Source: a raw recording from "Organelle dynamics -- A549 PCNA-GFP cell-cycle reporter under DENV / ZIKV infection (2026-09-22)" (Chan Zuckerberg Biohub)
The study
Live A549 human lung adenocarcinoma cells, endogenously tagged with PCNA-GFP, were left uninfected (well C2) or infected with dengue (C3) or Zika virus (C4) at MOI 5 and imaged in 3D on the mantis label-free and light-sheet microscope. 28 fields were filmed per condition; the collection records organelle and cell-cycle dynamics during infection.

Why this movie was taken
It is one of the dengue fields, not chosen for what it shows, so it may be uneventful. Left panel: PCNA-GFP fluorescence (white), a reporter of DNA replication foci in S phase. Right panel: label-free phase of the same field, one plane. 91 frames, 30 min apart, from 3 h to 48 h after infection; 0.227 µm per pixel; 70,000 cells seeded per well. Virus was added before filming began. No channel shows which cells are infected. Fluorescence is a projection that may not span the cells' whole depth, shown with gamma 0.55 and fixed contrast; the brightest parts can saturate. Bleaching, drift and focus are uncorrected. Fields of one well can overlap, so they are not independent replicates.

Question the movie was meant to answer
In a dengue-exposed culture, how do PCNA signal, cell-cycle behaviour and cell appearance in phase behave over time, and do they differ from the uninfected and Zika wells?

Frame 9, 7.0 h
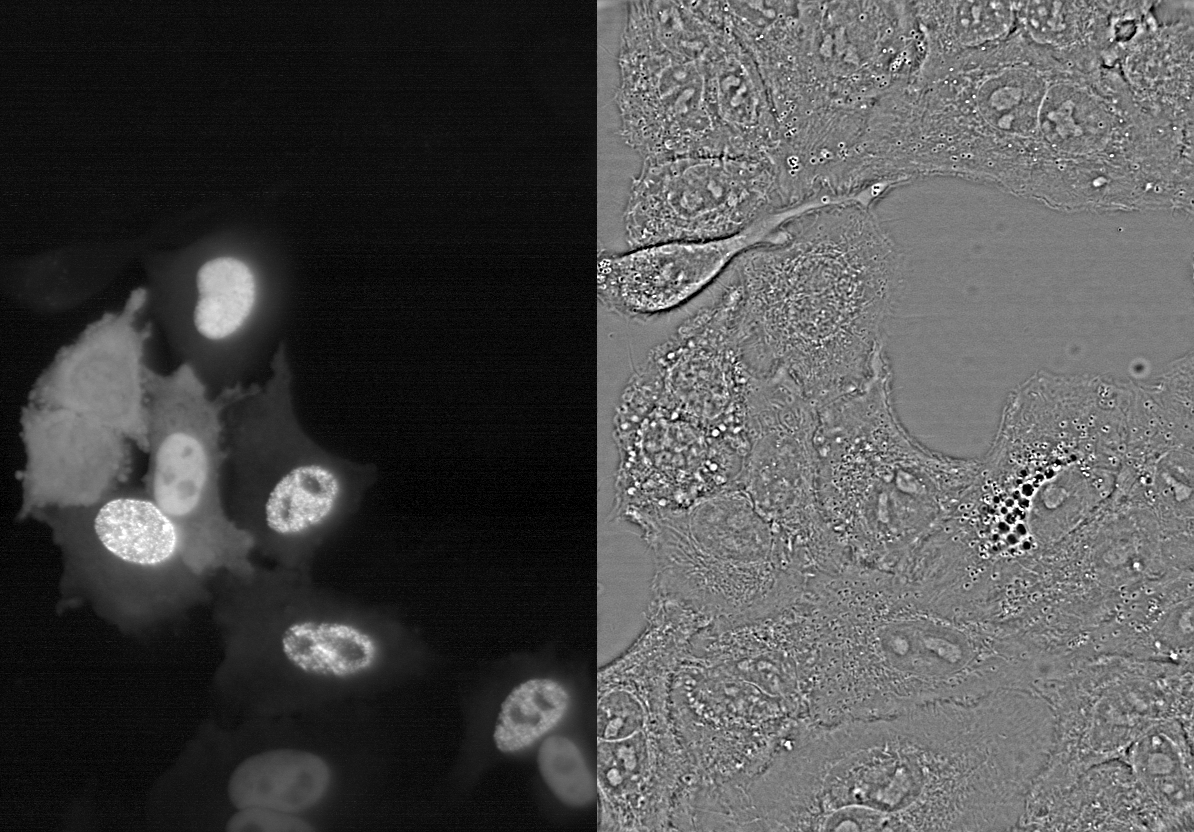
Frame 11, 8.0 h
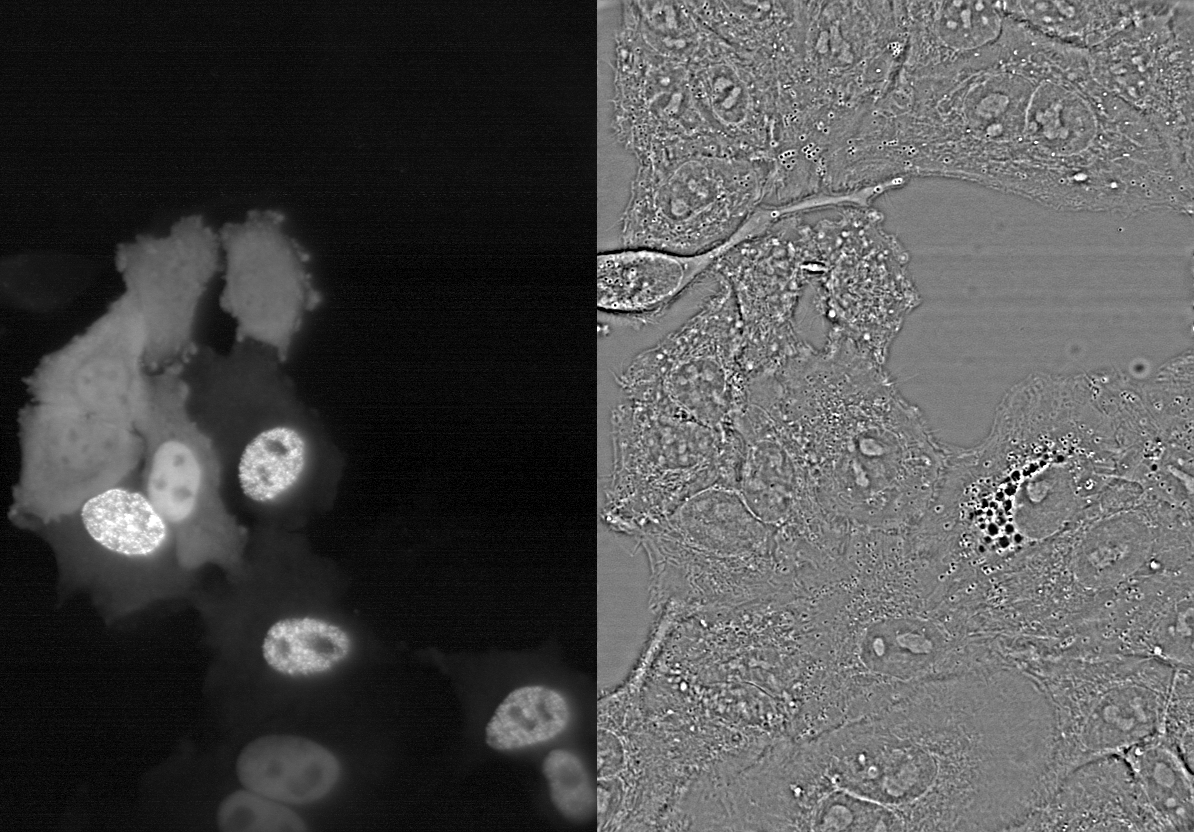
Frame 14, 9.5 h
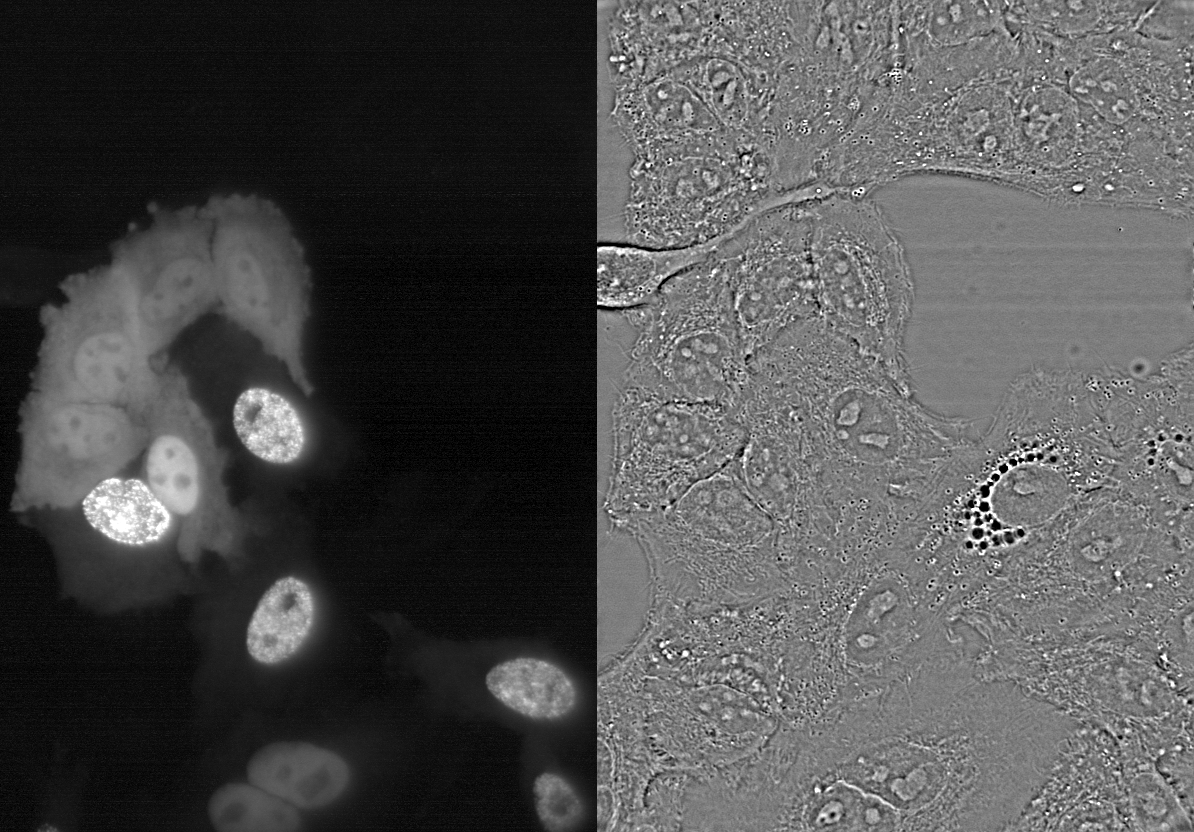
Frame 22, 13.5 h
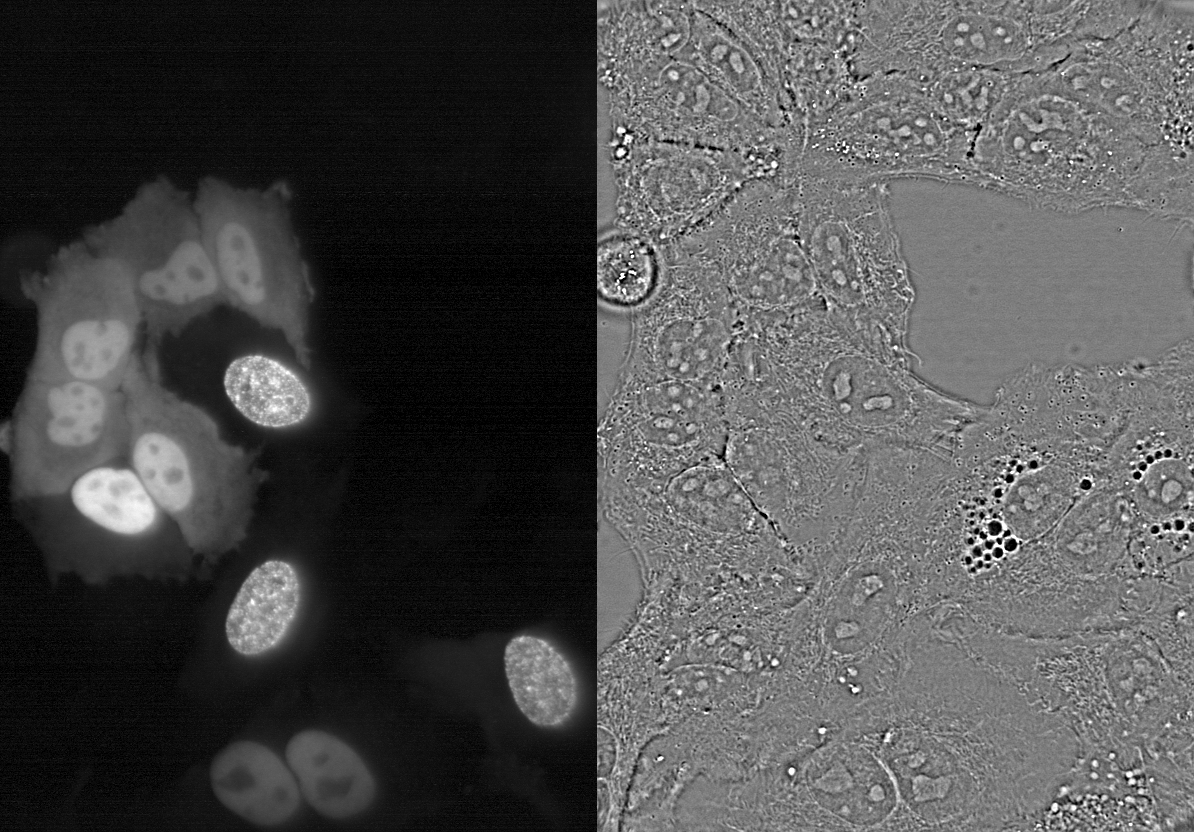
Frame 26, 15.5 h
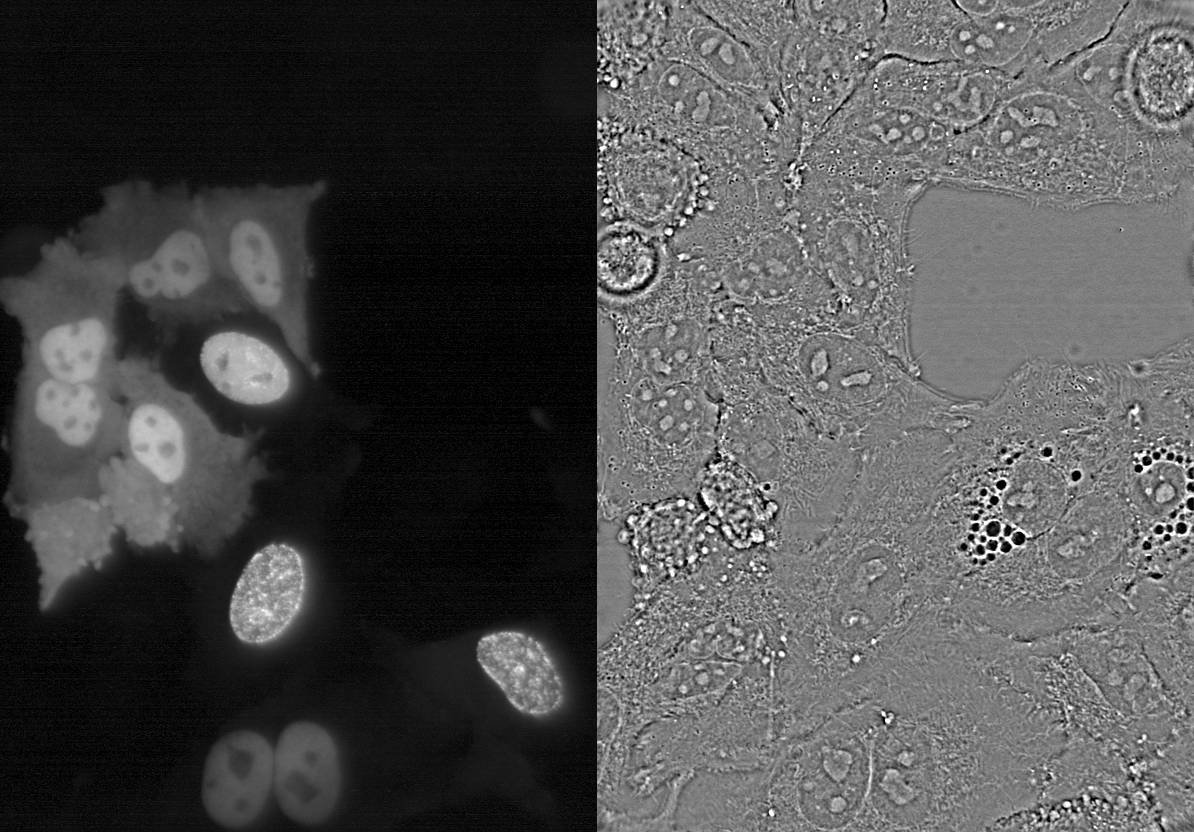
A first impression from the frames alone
Nuclear PCNA seems to recover more slowly in daughters born later. Seen: daughters of the 6.5 and 7.5 h divisions have nuclei clearly brighter than cytoplasm about 6-8 h after mitosis. Daughters of the 15 h division still show only modest nuclear contrast near 24-26 h, and the longer-lived one stays low to about 32 h. Inference: re-import or retention of PCNA may weaken as exposure lengthens. Flaviviral proteases have been reported to damage nuclear pore proteins, so an import defect is plausible, but cell thickness, PCNA level or a deeper G1/quiescent state could also explain it.

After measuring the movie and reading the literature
Slow nuclear PCNA recovery, cause not shown
In this dengue field the two later cell divisions measured (2 of 2) regained nuclear PCNA contrast more slowly than the two earlier ones, but 3 uninfected divisions were just as slow, so a virus-dependent slowdown is neither shown nor excluded.

What could not be tested comes first. No channel marks infection, the images are projections, and cell thickness and import were not measured. The decisive comparison, late births in other dengue fields, was not available in the two opened.

PCNA leaves the nucleus at mitosis and returns afterwards. The first reader saw daughters of the 15 h division stay grey longer than those of the 6.5 and 7.5 h divisions. The pixels agree: at 6 h of age sister-mean N/C is 2.25 (A) and 2.81 (B) but 1.53 (C); at 10 h 4.72, 4.04 and 2.10, whatever the gamma or black point. The surviving C daughter is mostly 1.5-2.0 at 12-17.5 h. A fourth division, D, born at 25.5 h, is also slow, though badly overlapped.

The evidence on the virus is divided. In dengue fields both late divisions (2 of 2) are below all five early ones at 6 h (exact p 0.095), and the uninfected divisions show no such split. But both late divisions sit in one field. In the uninfected well, 3 of 9 divisions with a 6 h value (1.64, 1.42, 1.79) are about as slow as C, all in one field. One of those cells, followed frame by frame, shows replication foci at frame 57 despite its low contrast. Over 17 divisions birth time does not predict the ratio (rho -0.08, p 0.76; dengue -0.31, p 0.50, n 7). The late Zika pair reaches about 4.2 at 4 h, yet one earlier Zika daughter was quicker at 2 h (4.47 v 2.20 and 1.65).

Brightness at mitosis correlates with a low ratio (rho -0.61, n 16; uninfected -0.83, n 8), but not significantly in dengue (-0.39, n 7), and it fails where it matters: A is brighter than C yet faster, and D is dim yet slow. Crowding, thickness and poor health remain plausible by inference; C2 dies at about 26.5 h. The projection could contribute, because cytoplasm above or below a nucleus lowers the ratio.

Nuclear pore damage by dengue protease is published in Huh-7 cells, with Nup98 loss at 24 h. The nearest work on the reporter finds PCNA low for 8-10 h after mitosis in healthy cells. The record has no paper.

Verdict: the difference is real for these pairs, slow recovery is not specific to dengue, and any dengue-specific dependence on birth time is unproven. The 28 fields per well, with 3D volumes and an infection label, would settle it.

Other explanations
(a) Dengue-dependent loss of PCNA import or retention (for example pore damage): about 8%. For: 2 of 2 late dengue divisions slow; DENV lowers Nup153/98/62 at 24 h in Huh-7 cells (PMC7354628). Against: 3 uninfected divisions as slow; Nup98 loss is dated to 24 h in DENV while C is low at 17-19 h after infection; both late divisions are in one field.
(b) Stress or dying-cell state, infected or not: about 12%. For: C2 dies at about 26.5 h, both C cells granular in phase. Against: C is low from 4 h of age, about 8 h earlier, in attached cells.
(c) Deeper G1/G0: about 5%. For: PCNA falls on cell-cycle exit (PMC5464964). Against: C's nuclear signal is flat; H1 entered S.
(d) Projection or ROI artefact: about 5% alone, and a contributor to any of the above. The projection sums cytoplasm over or under the nucleus, so thick or overlapping cells read low without any change in import. Gamma and black point excluded.

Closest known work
PMC5464964 (opened, passages), the nearest: endogenous mRuby-PCNA goes to cytoplasm at mitosis, nuclear level stays low for 8-10 h and then rises; falls on cell-cycle exit. Same: slow post-mitotic rise in healthy cells. Differs: RPE-1 and other lines, nuclear level rather than N/C, no virus.
PMC7354628 (opened, passages): DENV/ZIKV NS2B3 cleaves nucleoporins in Huh-7; a transport effect is proposed, not measured in the passages read. No PCNA, no post-mitotic cells there.
PMC13418484 and PMC11311332: search hits, not opened.
Left as new: only the unproven early/late contrast in one dengue field.

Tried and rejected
Cytoplasm ROIs at cell edges gave wild ratios (C1 at 16 h, U2 at 3.5 h, K at 1.5-2.5 h); points with spread above 25% were dropped, and the group tests were repeated without dropping. W1 at 8 h (1.00) is mis-seeded but passed the filter; the 8 h Zika value is not used as evidence, though it sits in the 8 h pooled correlation. Early Zika daughters: a check and all of a check except X1 at 2 h were mis-placed and discarded. Late frames of dengue field C3_0198 showed cell death and no division clean enough to measure. Regression of log N/C on birth time, cytoplasm brightness and dengue gave birth -0.018 to -0.027 per h and dengue -0.13 to +0.02; significance not tested, and brightness there shares the denominator. H1 at 13-15 h (about 1.1) uses cytoplasm overlapped by neighbours. The same reader placed ROIs unblinded.

